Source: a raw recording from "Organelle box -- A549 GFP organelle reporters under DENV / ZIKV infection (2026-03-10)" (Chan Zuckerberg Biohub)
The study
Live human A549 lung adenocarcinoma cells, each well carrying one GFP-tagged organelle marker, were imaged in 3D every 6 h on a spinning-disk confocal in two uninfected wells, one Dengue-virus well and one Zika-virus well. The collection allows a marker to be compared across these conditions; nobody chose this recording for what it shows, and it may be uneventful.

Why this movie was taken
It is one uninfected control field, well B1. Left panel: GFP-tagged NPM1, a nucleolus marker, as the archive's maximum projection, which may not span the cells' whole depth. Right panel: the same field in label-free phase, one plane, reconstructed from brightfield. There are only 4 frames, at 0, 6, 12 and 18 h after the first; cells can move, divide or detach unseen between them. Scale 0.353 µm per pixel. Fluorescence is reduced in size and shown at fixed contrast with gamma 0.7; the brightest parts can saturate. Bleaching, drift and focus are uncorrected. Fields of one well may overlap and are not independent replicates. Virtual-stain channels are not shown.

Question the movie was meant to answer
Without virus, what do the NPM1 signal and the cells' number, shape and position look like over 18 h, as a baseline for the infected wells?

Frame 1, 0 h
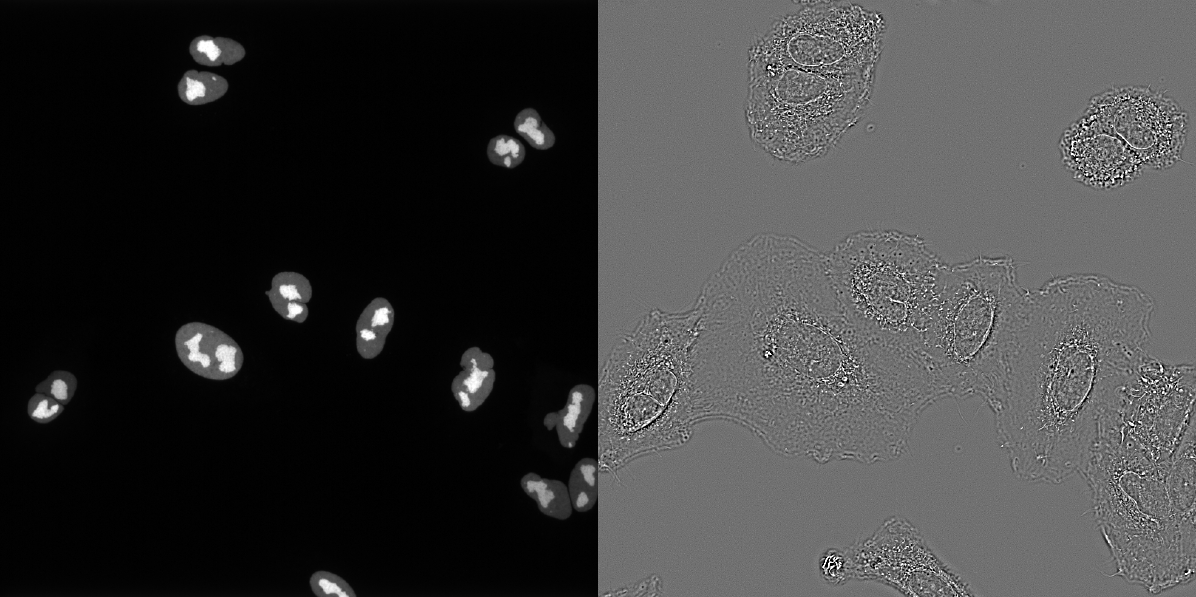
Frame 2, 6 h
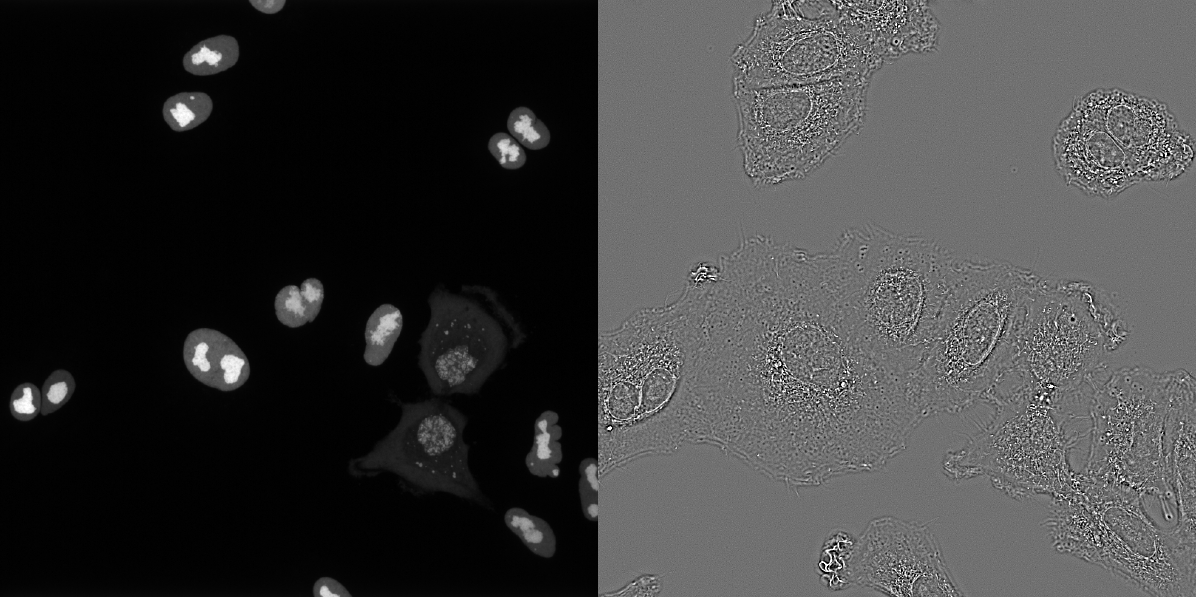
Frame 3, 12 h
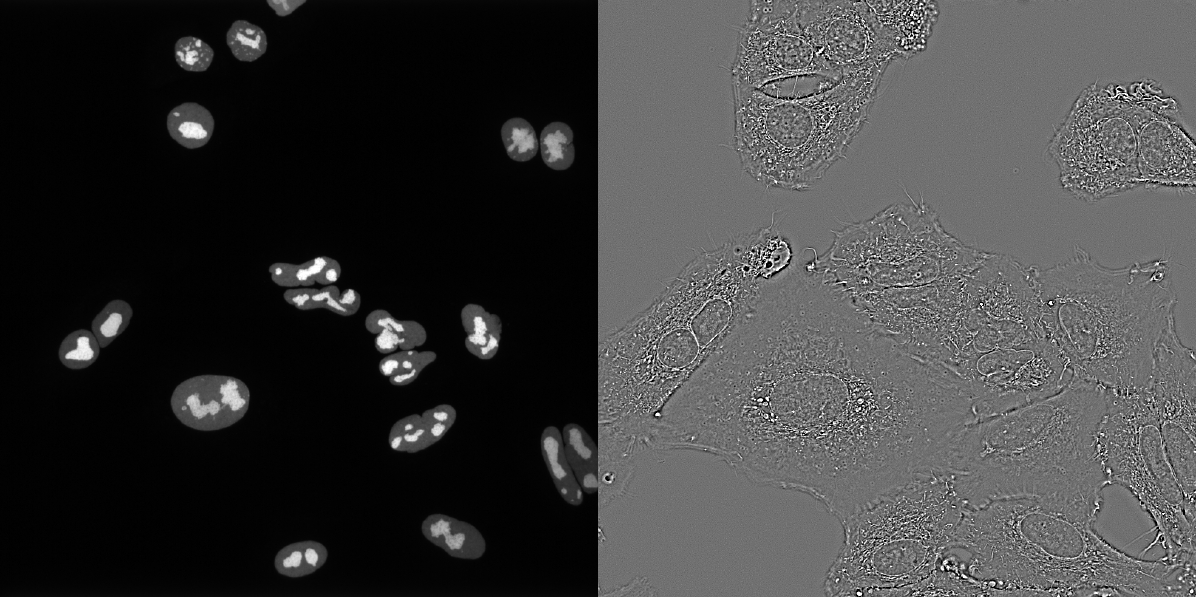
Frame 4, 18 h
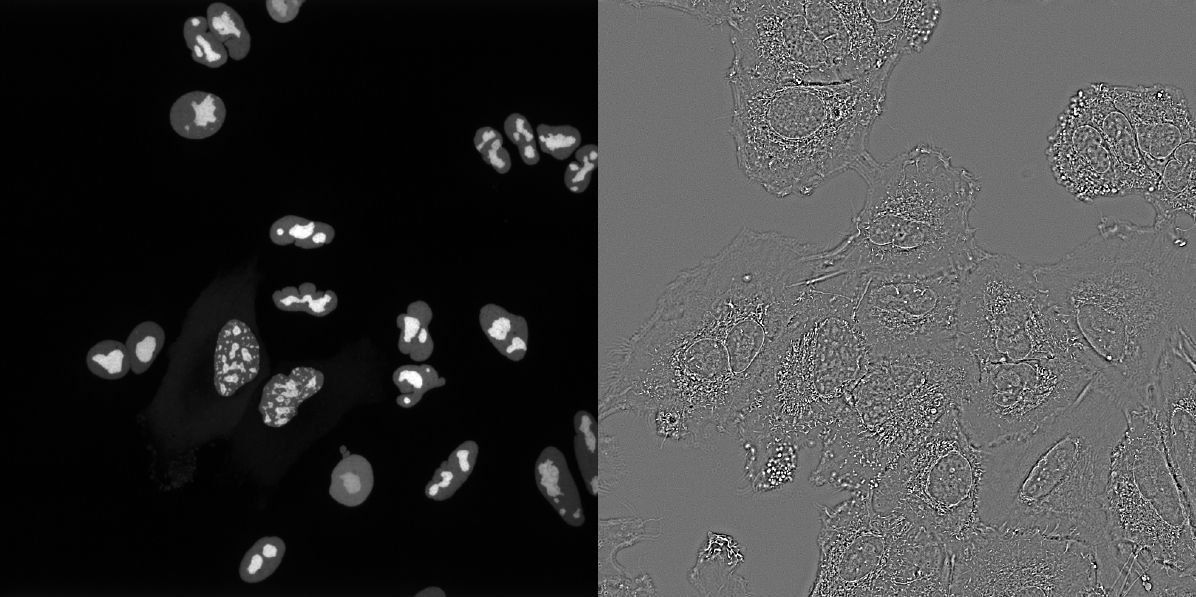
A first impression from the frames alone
Nucleoli often lose NPM1 contrast or fray in the frame before division, perhaps for longer than prophase. Of about seven inferred mothers, five show frayed, more lobed or dimmer nucleoli in the preceding frame. The exceptions are the lobed chain nucleus at 0 h and the upper top-left nucleus at 6 h, both still compact. Prophase normally takes well under an hour, so a single snapshot every 6 h should rarely catch it. Seeing the change in most mothers suggests a loosening that begins hours earlier, perhaps in G2, through kinase activity, altered rRNA synthesis or nucleolar growth. Bleaching and growth of the nucleus could lower brightness but would not by themselves fray the edges. The sample is small and the pattern was noticed afterwards.

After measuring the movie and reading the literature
Nucleoli often dim and roughen before cell division
In four movies of uninfected lung cancer cells, the nucleolus dimmed in all 13 nuclei that could be followed to the last picture before they divided, against 16 of 27 nuclei that did not divide next, and it usually became larger and rougher, but when this begins and why are untested.

Human nucleoli dissolve in prophase, usually within an hour, so pictures 6 h apart should rarely catch it. The first reader nevertheless thought most mother nuclei looked frayed or dim. The decisive tests, fast imaging, a cell-cycle reporter and z-stacks, cannot be run here, and a small check in two infected movies went against the edge measure (4 mothers).

What is seen holds in four uninfected movies. I undid the display gamma, hand-linked nuclei and compared 21 mothers in their last frame with 89 nucleus-frames that did not divide next. In the main movie five of seven mothers have low nucleolar contrast; the reader's two exceptions are real. Without that movie, mothers still have softer (AUC 0.23) and rougher (AUC 0.69) nucleoli, but lower contrast is only a trend (p=0.07) and is reversed in one movie.

Followed cell by cell, nucleoli dimmed in 13 of 13 mothers and 16 of 27 others; 11 of 13 became dimmer, larger and rougher, against 7 of 27. Dimming, contrast loss and roughening survive adjustment for nuclear growth. Without the main movie dimming is 7 of 7 against 11 of 18, its size still differs (p=0.017), but the changes in edge and nucleolar area do not. Defocus, bleaching and saturation do not explain the association.

Timing is inferred. At 6-12 h before division nuclei resemble the rest, so the change belongs to the last 6 h. A one-hour prophase predicts about 8 of 21 mothers in the softest-edge quartile; 18 are there, and 9 of 14 outside the main movie. Yet low contrast (9 of 21) and roughness (7 of 21) are no commoner than prophase alone would give. A start before prophase is therefore about an even bet.

The cause is untested. Nucleoplasm fell in 10 of 13 mothers, so NPM1 seems to spread within a larger, indented nucleolus more than leak out; two chain nuclei at 6 h show true redistribution. Ordinary growth or flattening seen through a maximum projection remains the main rival. Fates and measures were chosen by eye or afterwards, and frayed non-dividers exist, so this does not predict division in a single cell.

No paper accompanies the record. The nearest I opened shows NPM1 leaving chromatin at the very start of prophase, with visible change later (PMC8823707); larger nucleoli at G2/M are also known (PMC6879204). What is left as new is modest: a visible change tied to division outcome in undrugged cells.

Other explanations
1. Ordinary G2 growth and flattening, seen through a maximum projection (about 25%). For: area predicts division (AUC 0.75), median brightness loss (-0.39) equals area gain (+0.41), snapshot ratio weakens after area adjustment. Against: within-cell dimming and ratio survive growth adjustment (p=0.0001, 0.0002), and in nuclei of at least 190 µm2 16/19 mothers are in the soft quartile. Nuclear height is unmeasured.
2. Prophase only, added to mild background variation (about 15%). For: ratio and roughness counts (9/21, 7/21) match it. Against: 18/21 soft edges and 13/13 dimming.
3. Fate-calling and post-hoc choice as the whole cause (about 6%). For: main, where it was noticed, is strongest; infected test failed. Against: edge AUC 0.23 without main; probable mothers change little (0.21).
4. Focus, bleaching, saturation or display (about 4%). Against: sharper outer edges, stable integrated GFP, unsaturated nuclei unchanged, within-frame permutation.

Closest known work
NEAREST OPENED: PMC8823707 (passages), chicken DT40 entering mitosis: nucleolar changes dominate earliest prophase and movement of NPM1 away from chromatin is among the first, long before nucleolar shape changes are visible. Same: NPM1 is affected early. Differs: minutes after CDK1 release, proteomics, morphology late. Left as new: a change visible in the last frame before division in unsynchronised A549 cells, compared with non-dividers.
PMC6879204 (opened): HeLa NPM-DsRed; nucleoli fewer and larger by G2/M arrest, rougher after ATP depletion or Pol II inhibition. Same: larger late in the cycle. Differs: passages read do not compare roughness or contrast by cycle stage or division outcome.
PMC10338514 (passages): nuclear-envelope fluctuations rise from late G2 with chromatin condensation. Same: G2 onset of structural change. Differs: envelope; no nucleolar measurement found.
PMC13144362 (passages): Ki-67-dependent chromatin invaginations make nucleoli irregular; no pre-division timing found.
PMC12008674 (abstract only): CDK1 and PLK1 rise gradually through G2; nucleoli not mentioned there.

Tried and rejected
Defocus: outer-edge control. Bleaching and exposure: integrated GFP, within-frame permutation. Saturation: unsaturated nuclei only. Size: area adjustment, area matching and growth adjustment; these leave edge and within-cell dimming but weaken snapshot ratio and roughness. One movie driving it: leave-one-out; the within-cell edge and nucleolar-area changes do not survive leaving out main. Merged-nucleus fragments: removed, edge AUC 0.16. Newborn nuclei: removed. Probable mothers: added, little change. Nucleolar area fraction and whole-outline shape factor: null. Infected movies: not reproduced. Ambiguous nuclei (for example main 18 h #20) left out. First segmentation missed dim nuclei and was redone.

